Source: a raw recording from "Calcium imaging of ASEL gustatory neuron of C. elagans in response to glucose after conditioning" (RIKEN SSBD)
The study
Adult worms were kept overnight on NaCl-free plates with 100 mM glucose (conditioned) or without glucose (naive), then held in a microfluidic device while glucose at the nose was stepped down and back up. Groups are naive wild type (control), conditioned wild type and conditioned unc-13(e51), a mutant defective in synaptic transmission.

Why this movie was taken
It is one of several recordings of conditioned unc-13(e51) worms, collected for comparison with the wild-type groups; it was not chosen for what it shows. The head is filmed, with the FRET calcium indicator YC2.60 in ASEL. Left: CFP; middle: YFP (shared grey scale, gamma 0.65); right: YFP/CFP ratio, blue (1.7 or less, lower calcium) to red (5.0 or more, higher), brightness following total fluorescence. Colour at dim edges or in autofluorescent tissue is not a calcium readout. Glucose: 15 mM, 0 mM from about frame 101 (54 s), 15 mM from about frame 201 (109 s); switch frames are inferred. 241 frames, about 0.54 s apart, 0 to 131 s; 0.4 µm per pixel. Background-subtracted and smoothed; no motion, bleaching or bleed-through correction.

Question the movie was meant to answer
Does the ratio in ASEL change when glucose is removed or returned in a conditioned unc-13 worm, and if so, when and in which direction?

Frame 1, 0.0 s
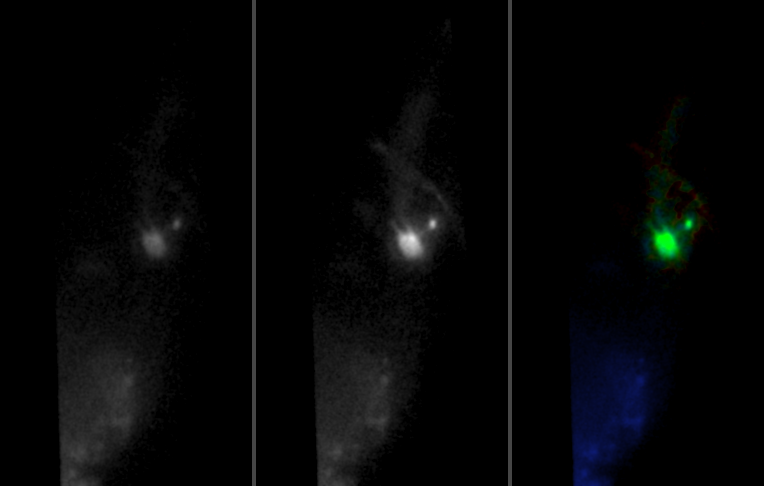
ASEL, the left ASE taste neuron, is at an intermediate calcium level while 15 mM glucose bathes the nose: its soma shows a fairly even YC2.60 ratio near the middle of the scale, as does a small bright spot beside it, probably part of a process or a swelling on it. The faint band running toward the nose is probably the dendrite, whose ciliated tip samples the outside fluid; at roughly 10 µm across it is far too wide for a dendrite in focus, so it is probably blurred, or mixed with other tissue. The thin, oblique, curving strand ahead of the soma is probably the axon entering the nerve ring. Both are too dim for local colour along them to be trusted. The low-ratio tissue behind is probably autofluorescent intestine, so it says nothing about calcium.

From other work, ASEL is excited by rising NaCl: cGMP signalling opens TAX-2/TAX-4 channels, the cell depolarizes and calcium enters (PMC6401061). Calcium binding brings the sensor's CFP and YFP closer together, raising YFP/CFP. Here the test is glucose removal and return after overnight glucose exposure without NaCl. UNC-13 primes synaptic vesicles, so a response in this mutant would point to sensing within ASEL, or to signals that need little UNC-13, such as gap junctions. One frame cannot show whether this level is steady or already adapted to glucose.

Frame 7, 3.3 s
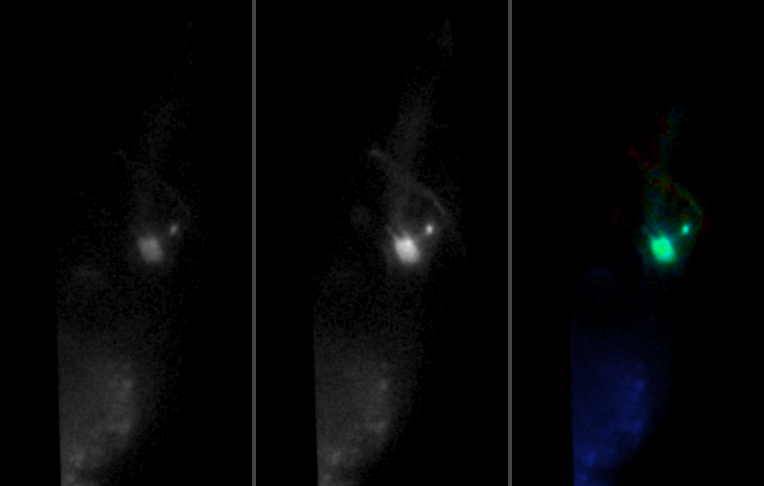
ASEL's calcium is probably falling while glucose stays at 15 mM, so this is not a response to the glucose switch. The YC2.60 ratio in the soma declines from about 3.2, near the middle of the scale, to about 2.9, mostly after about 1 s, and the small spot beside it falls with it, with no clear lead of either. The decline runs the same way over successive frames, beyond flicker, so the first level was not a steady baseline.

CFP brightens by about a tenth while YFP dims by only about 2%, the opposite changes expected when calcium leaves the sensor and FRET drops. Pumps and exchangers may be clearing calcium after earlier activity, perhaps spontaneous or triggered when the excitation light came on. Bleaching of YFP would also release CFP from quenching, but so small a YFP loss would hardly raise CFP this much. The head also slides back from the nose by about 2 µm, so a focus change could contribute. Continued drift would favour bleaching; a rebound would favour calcium, and either way the later glucose steps must be judged against this moving baseline.

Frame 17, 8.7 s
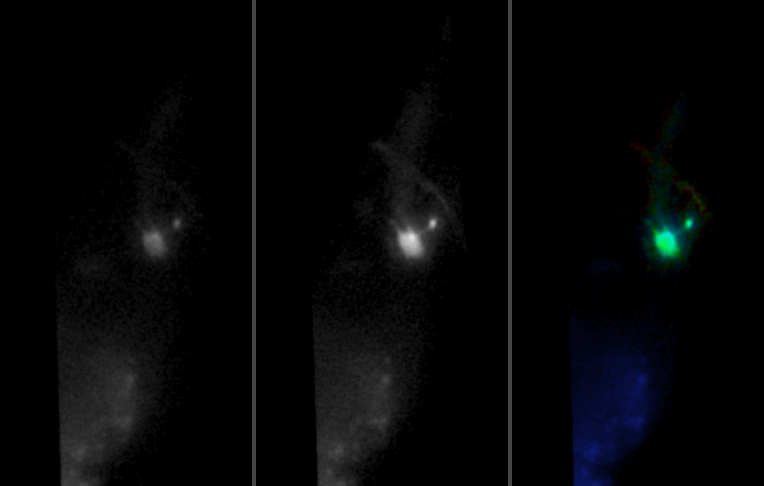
ASEL's calcium probably dips and then partly recovers while glucose stays at 15 mM, so the neuron seems to be fluctuating on its own rather than answering the stimulus. The soma ratio keeps falling to about 2.7 by 5.5 s, then climbs to about 2.9 by 7 to 8 s and holds there, regaining less than half of what it lost since the start. The small spot beside it dips and partly recovers too. Lost YFP would not return within seconds, so bleaching cannot explain the rebound. Movement might contribute: the head slides back from the nose by about 3 µm as the ratio falls and returns as it recovers, so some of the swing could be a change of focus.

If it is calcium, entry through voltage-gated channels probably weakened and then strengthened as ASEL's membrane potential drifted. Because this worm lacks normal UNC-13, the drift may arise within ASEL or through gap junctions, though residual or peptide signalling remains possible. A glucose response must therefore stand out from these swings, which last several seconds.

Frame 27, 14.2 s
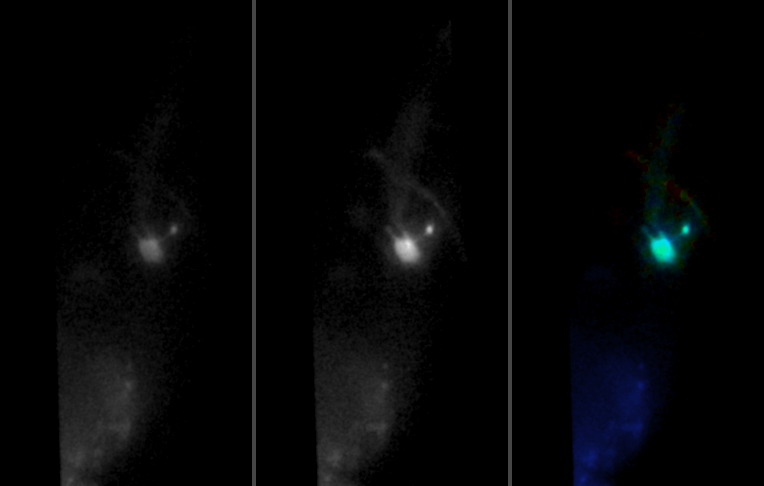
ASEL's calcium is probably sinking again with glucose still at 15 mM, so the partial recovery by 8.7 s did not set a lasting baseline. The soma's YC2.60 ratio slips from about 2.9 to 2.7, already below the middle of the scale, and unevenly: it dips by 9.8 s, partly returns at 10.4 s, then drifts down, with most of the loss after about 11 s. The small spot follows a similar course and stays at or below the soma's level, so the change is shared by both compartments.

Calcium entry has probably weakened again while pumps and exchangers keep removing calcium, as would happen if the membrane potential were wandering at rest. Because the early dip reversed, bleaching alone cannot explain the whole record, but slow YFP loss could underlie this second decline. The head also shifts slightly, and a small focus change could contribute. Any glucose-removal response must exceed this unprompted drift.

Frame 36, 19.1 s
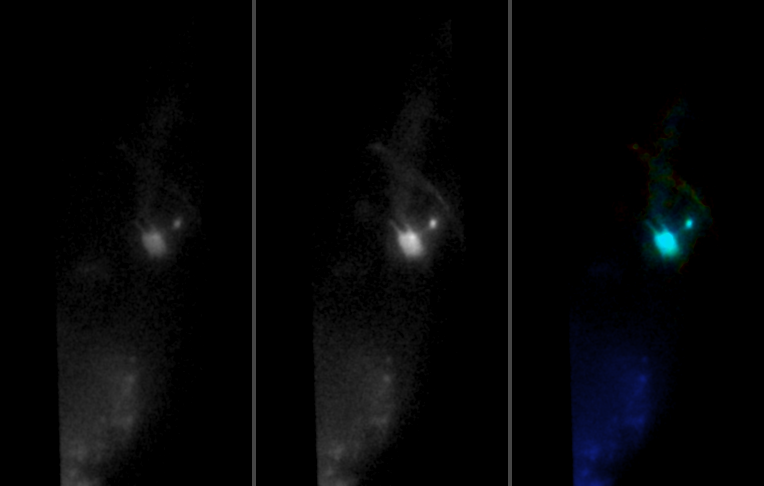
ASEL's calcium probably sinks a little further and then nearly levels off, still in 15 mM glucose and some 35 s before the inferred removal step. The soma's YC2.60 ratio slips unevenly until about 17.5 s, with a slight hold near 15.8 s, then stays low with little further change. The small spot beside it also declines modestly and ends at or just below the soma's level, so the trend is still shared rather than confined to one compartment.

A slowing fall would fit calcium entry and extrusion approaching balance at a lower resting level, perhaps because fewer voltage-gated channels are open. Unlike the early dip, this decline has lasted several seconds without a clear rebound, so a contribution from YFP bleaching becomes harder to exclude; neither channel alone settles it. The head shifts slightly toward the nose at the end, but most of the decline came first, so that shift is not its main cause.

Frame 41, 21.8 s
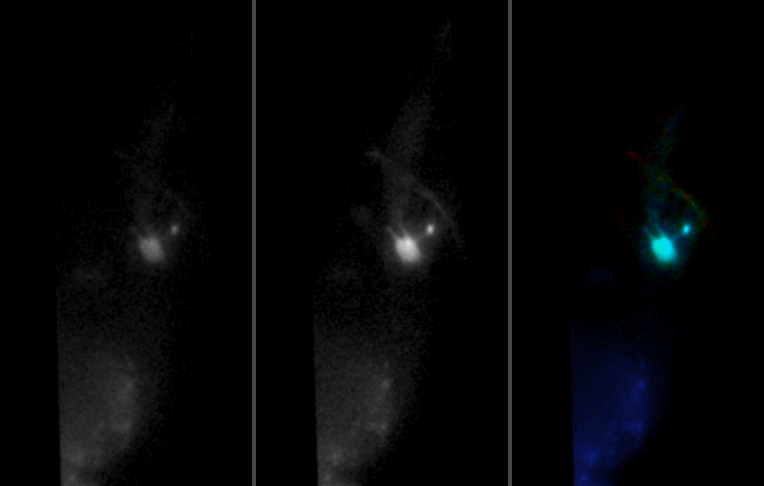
ASEL's calcium holds roughly steady at its lower level in 15 mM glucose. The soma's YC2.60 ratio edges up slightly around 20 s and slips back by 21.3 s, a change too close to the frame-to-frame flicker to count as a calcium event. The small spot beside it stays at or just below the soma's level, with no separate signal of its own.

The earlier fall has therefore at least paused, which fits calcium entry and extrusion being close to balance. A plateau this short cannot exclude slow YFP bleaching, since a small calcium rise could offset it. The head slides back slightly from the nose while the ratio barely changes, so displacements of this size probably do not distort the soma reading much. With removal still about 32 s away, this is a baseline reading and says nothing yet about glucose sensing in the conditioned unc-13 worm.

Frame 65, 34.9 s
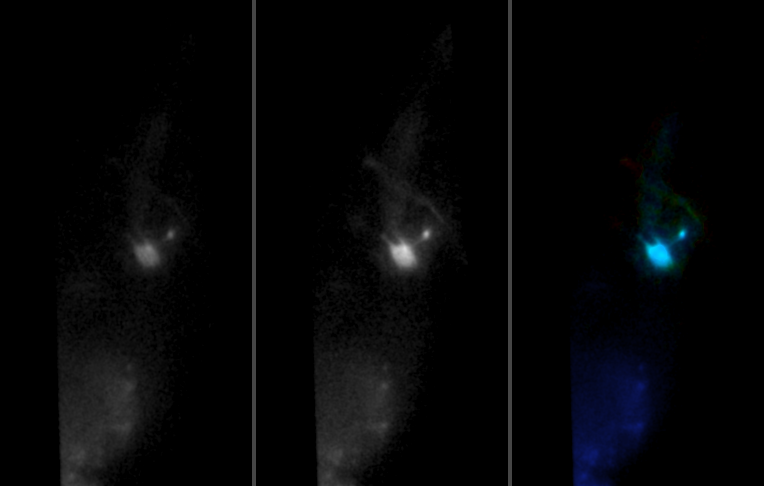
ASEL's calcium probably resumes its slow, small swings in unchanged 15 mM glucose, so the brief plateau was not a settled baseline. The soma's YC2.60 ratio edges up by 24.0 s, dips by 26.2 s, recovers by 28.4 to 30.6 s, then slips from about 32.8 s to a low level of about 2.4 at 34.9 s, some 19 s before the inferred removal. The small spot dips and recovers in parallel. A thin link now joins it more clearly to the soma, which supports its being a swelling on one of ASEL's own processes.

The recovery after 26.2 s is only about 0.1 in ratio. YFP bleaching cannot produce it, but it is small beside the loss of about 0.6 or more since the start, so bleaching could still underlie part of the slow trend. The dip came with little displacement; the head slides back by about 2 µm around 30 s, while the ratio is high, and stays there as it falls. Probably ASEL's membrane potential is wandering, varying calcium entry in both compartments. Since this continues with UNC-13 function impaired, it may arise within the cell, though gap-junction or peptide input remains possible.

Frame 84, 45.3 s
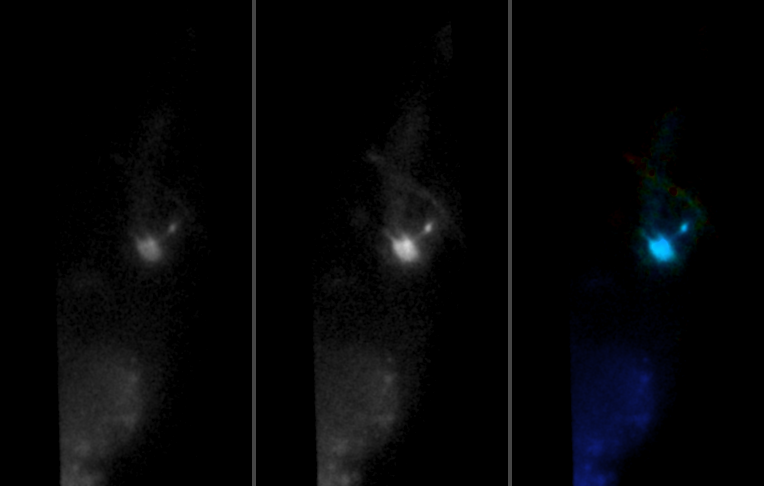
ASEL's calcium stays low in 15 mM glucose and steps down slightly late in the interval. The soma's YC2.60 ratio flickers around 2.4 from 34.9 to 40.9 s, slips by a little under 0.1 by 42.6 s and stays near 2.35 to 45.3 s. The ratio at 40.4 s is uneven across the soma, strongest along one edge, but the soma as a whole is no higher than a few seconds before, so this is a slight mismatch between the two channels rather than a calcium event. The swelling on the nearby process shows no separate rise.

Calcium entry and extrusion are probably close to balance again, with smaller swings than earlier, although slow YFP bleaching could still be pulling the ratio down. The head slides slightly toward the nose by the end, after the small fall had begun. With removal about 9 s away, this low level is the most relevant baseline: it leaves ample room to detect a rise, but a further fall would be harder to separate from drift.

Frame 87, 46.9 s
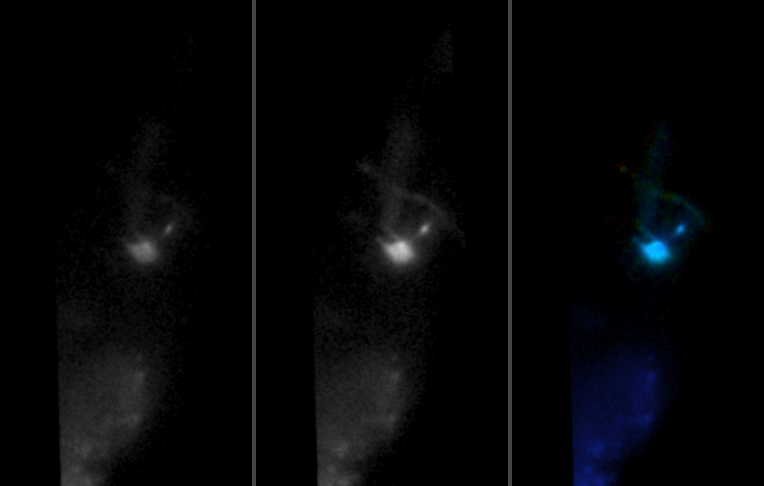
ASEL's calcium stays low in 15 mM glucose, perhaps slipping a little further. The soma's YC2.60 ratio is steady near 2.3 and at most marginally lower at 46.9 s, while the swelling on its process drops slightly from about 46.4 s. Both changes are close to the frame-to-frame flicker, so I would not call this a calcium event; it fits calcium entry and extrusion staying near balance at the low end of the earlier swings.

The main change is that the worm moves its head between 46.4 and 46.9 s: the soma shifts about 2 µm, mostly sideways and slightly back from the nose, and looks broader and less sharp, probably smeared by moving during the exposure. The head muscles probably bent or rolled the head a little. The probable axon ahead of the soma is no brighter than before, and its changing colour is not a calcium signal. With removal about 7 s away, the pre-stimulus baseline remains low but not fully still.

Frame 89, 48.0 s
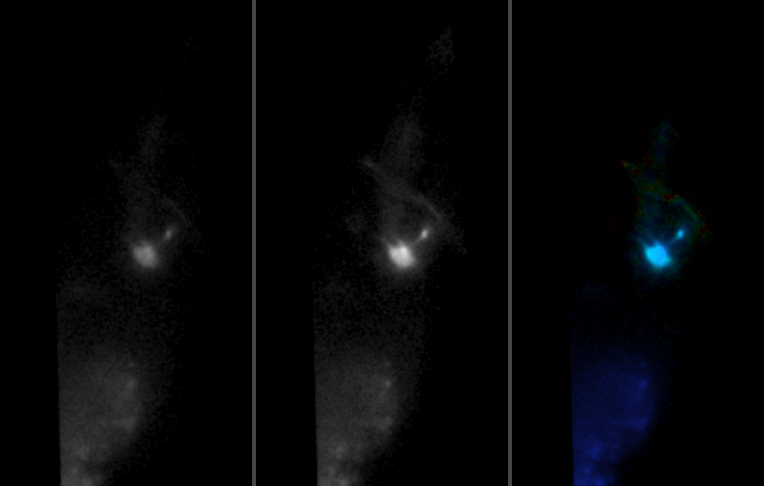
ASEL's calcium stays low in unchanged 15 mM glucose. The soma's YC2.60 ratio is at most marginally higher by 48.0 s than at 46.9 s, as is that of the swelling on its process. The difference is no larger than the earlier flicker and comes while the head is moving, so it is not a calcium event. Calcium entry and extrusion probably remain near balance, and the slight slip at 46.9 s did not start a sustained fall.

The worm is still shifting its head slightly: the soma moves a little further back from the nose and looks more compact, while the probable axon ahead of it appears straighter. This fits a small bend or roll, probably from head muscle activity, bringing the cell into a different view. The patchy high ratios along that dim strand are probably channel mismatch or noise, not local calcium entry. Glucose removal is still about 6 s away.

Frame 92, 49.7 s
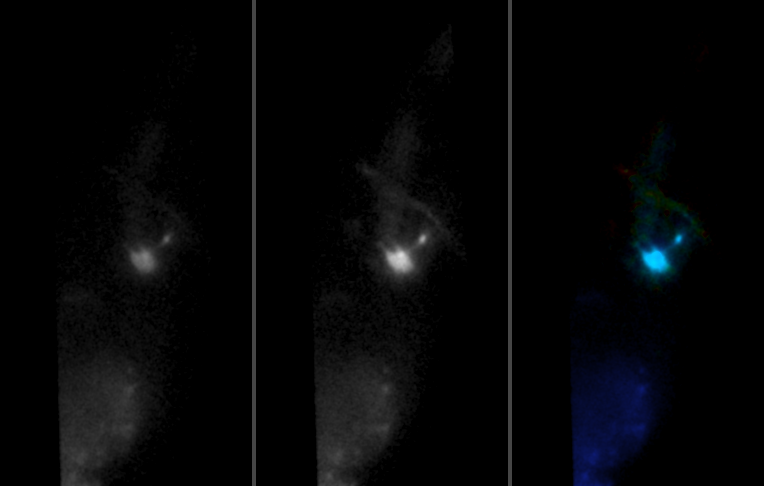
ASEL's calcium stays low in 15 mM glucose and may be edging up, but not enough to call an event. The soma's YC2.60 ratio is slightly higher at 49.1 and 49.7 s than at 48.0 s, by about 0.04, continuing the marginal rise after 46.9 s, while the swelling on its process changes little if at all. At 49.1 s the higher ratio lies mainly along one side of the soma, as a slight misalignment of the two channels while the head moves could produce; by 49.7 s it is more even, so a small real rise remains possible. If so, calcium entry is slightly outpacing extrusion, as in the earlier unprompted swings.

The worm's head shifts forward a little at 48.6 s and then back from the nose by almost 3 µm, at least as far as in the movement around 46.9 s. With glucose removal about 4 s away, a slight upward drift now could be mistaken for the start of a response.

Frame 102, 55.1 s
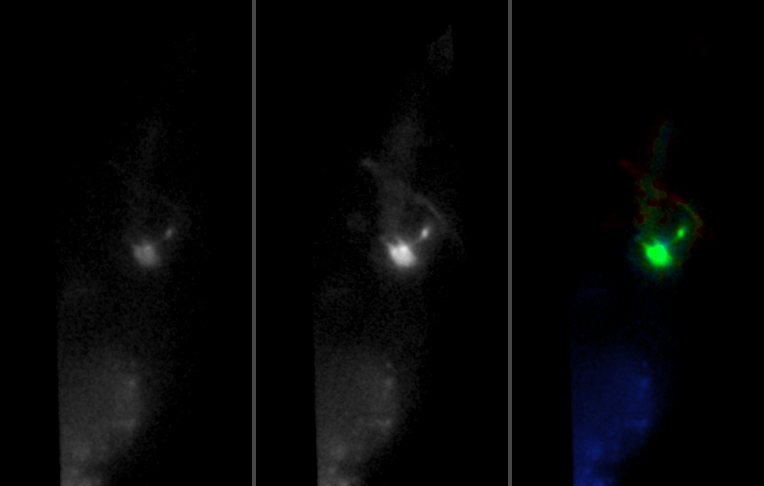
ASEL's calcium rises abruptly as glucose is removed, the first change here that clearly stands out from the unprompted swings. The soma's YC2.60 ratio stays low and sags slightly by 54.0 s, so the possible upward drift did not continue; by 55.1 s, about a second after the inferred switch, it has jumped to near mid-scale. CFP dims while YFP holds or brightens, as expected when calcium increases FRET, and the tissue behind keeps its ratio. The head shifts slightly toward the nose, but movement alone should not produce this opposite, cell-wide change.

The swelling on the process rises too, so ASEL has probably depolarized, opening voltage-gated calcium channels in both compartments. The level resembles that at the start; the speed and timing set it apart. With UNC-13 impaired, this favours sensing within ASEL or input needing little UNC-13, although the switch time is inferred and a flow or osmotic stimulus remains possible.

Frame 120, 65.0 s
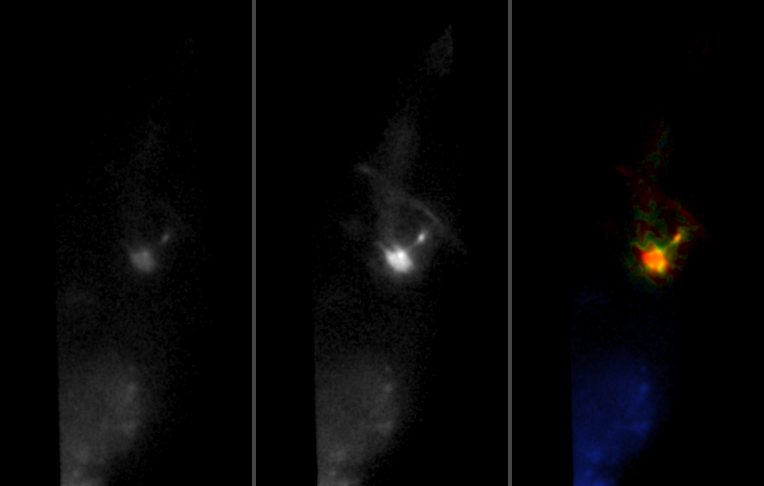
ASEL mounts a strong calcium response to the inferred glucose removal, then begins to relax while glucose is still absent. The soma's YC2.60 ratio climbs from mid-scale at 55.1 s to about 4.9 by 60.0 to 62.2 s, roughly double its pre-removal level and just short of the top of the scale, and is down to about 4.6 by 65.0 s. CFP dims while YFP stays bright, the tissue behind does not change and the head barely moves, so movement or bleaching cannot explain the rise. It also far exceeds every unprompted swing.

The swelling follows the same course, level with the soma and with no lead that these frames can resolve, so depolarization probably reached both compartments almost together. Sustained depolarization probably kept calcium entry above extrusion for about 6 s; then adaptation or channel inactivation let clearance win. ASEL's calcium response to NaCl increases is also described as a transient in other work (PMC8429449). Impaired UNC-13 function has not abolished this response, favouring sensing within ASEL, though a flow or osmotic stimulus remains possible.

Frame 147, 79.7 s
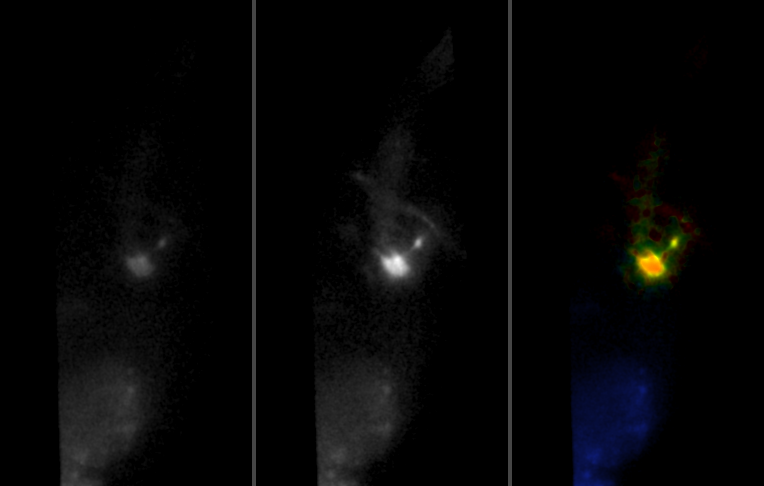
ASEL keeps its calcium high for some 25 s after the inferred glucose removal, relaxing only partway. The soma's YC2.60 ratio holds near 4.65 until about 68 s, so the fall noted by 65.0 s was not yet a steady decline. It drops mostly between 67.7 and 71 s, then levels off at about 4.4 through 79.7 s, still close to twice the low level before removal. The swelling follows and settles at about the soma's level, within its larger flicker.

Adaptation or partial channel inactivation has probably reduced calcium entry, but enough persists to balance extrusion at a raised level. That suggests ASEL stays partly depolarized while glucose is absent; slow calcium clearance alone would fit the plateau less well. In other work ASEL's depolarization likewise lasts as long as NaCl is applied, and its depolarization needs the L-type calcium channel EGL-19 (PMC6401061); the same channel could be sustaining entry here. A lasting response also argues against a brief flow artefact at the switch, though an osmotic effect remains possible. The head barely moves until a slight backward shift at the end, after most of the fall.

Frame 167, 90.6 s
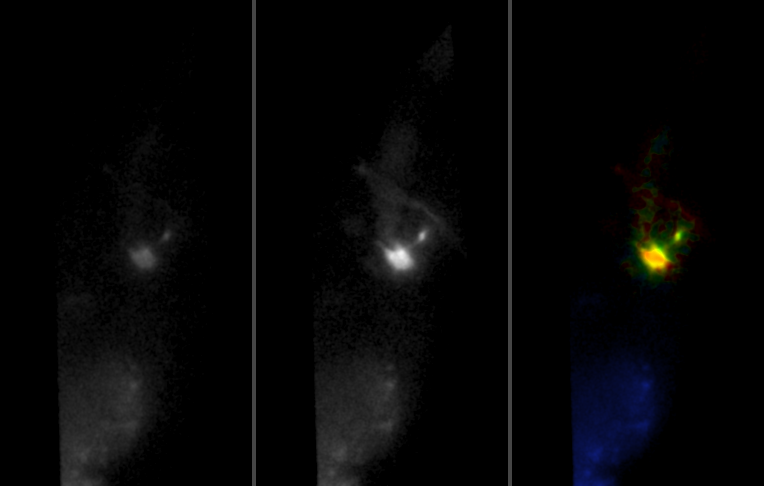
ASEL holds its plateau for about another 6 s without glucose and then slips slightly to a lower but still raised level. The soma's YC2.60 ratio stays near 4.4 until 86.2 s; the higher, patchy value at 81.3 s lasts a single frame and is gone by the next, so it is flicker or channel mismatch rather than a resurgence. The ratio then falls to about 4.2 by 89.0 s and touches about 4.1 at 90.1 s, still far above the pre-removal level. The swelling falls too, somewhat further than the soma.

Adaptation or channel inactivation has probably let extrusion gain slightly on calcium entry, with the cell still partly depolarized. Slow YFP bleaching could add to the decline, but it would not start so late or so suddenly. The recovery at 90.6 s, to about 4.3, is uneven and comes as the head shifts toward the nose, so it is not clearly a calcium event. Glucose returns in about 18 s, and any fall then must be steeper than this drift.

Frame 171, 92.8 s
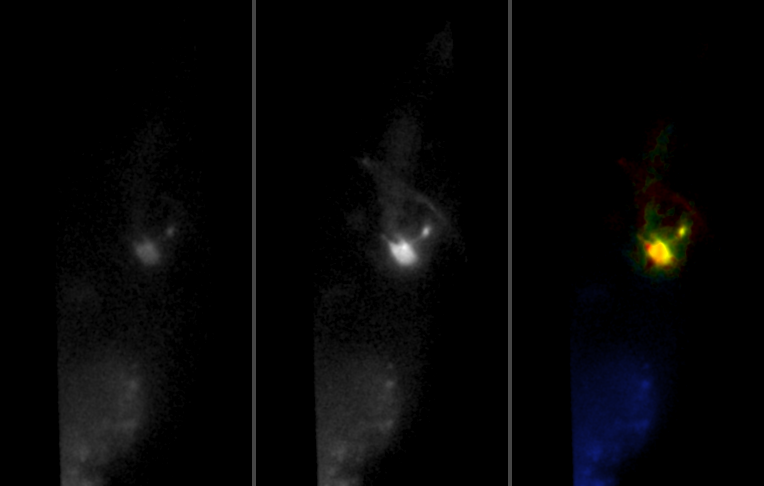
ASEL keeps its calcium raised, with no clear net change, about 38 s after the inferred glucose removal. The soma's YC2.60 ratio dips slightly at 91.2 s and returns by 91.7 s, and the swelling on its process flickers without a trend, staying below the soma. The slight recovery noted at 90.6 s has therefore broadly held, so the decline to 89.0 s has at least paused. Calcium entry and extrusion are probably close to balance at this raised level, as expected if ASEL remains partly depolarized without glucose.

The worm's head creeps slightly toward the nose, and by 92.8 s the highest ratio hugs one edge of the soma while the rest barely changes; this is probably channel mismatch from the movement, not local calcium entry. Slow YFP bleaching could still mask a small rise. Glucose returns in about 16 s, so this raised level leaves ample room to detect a fall.

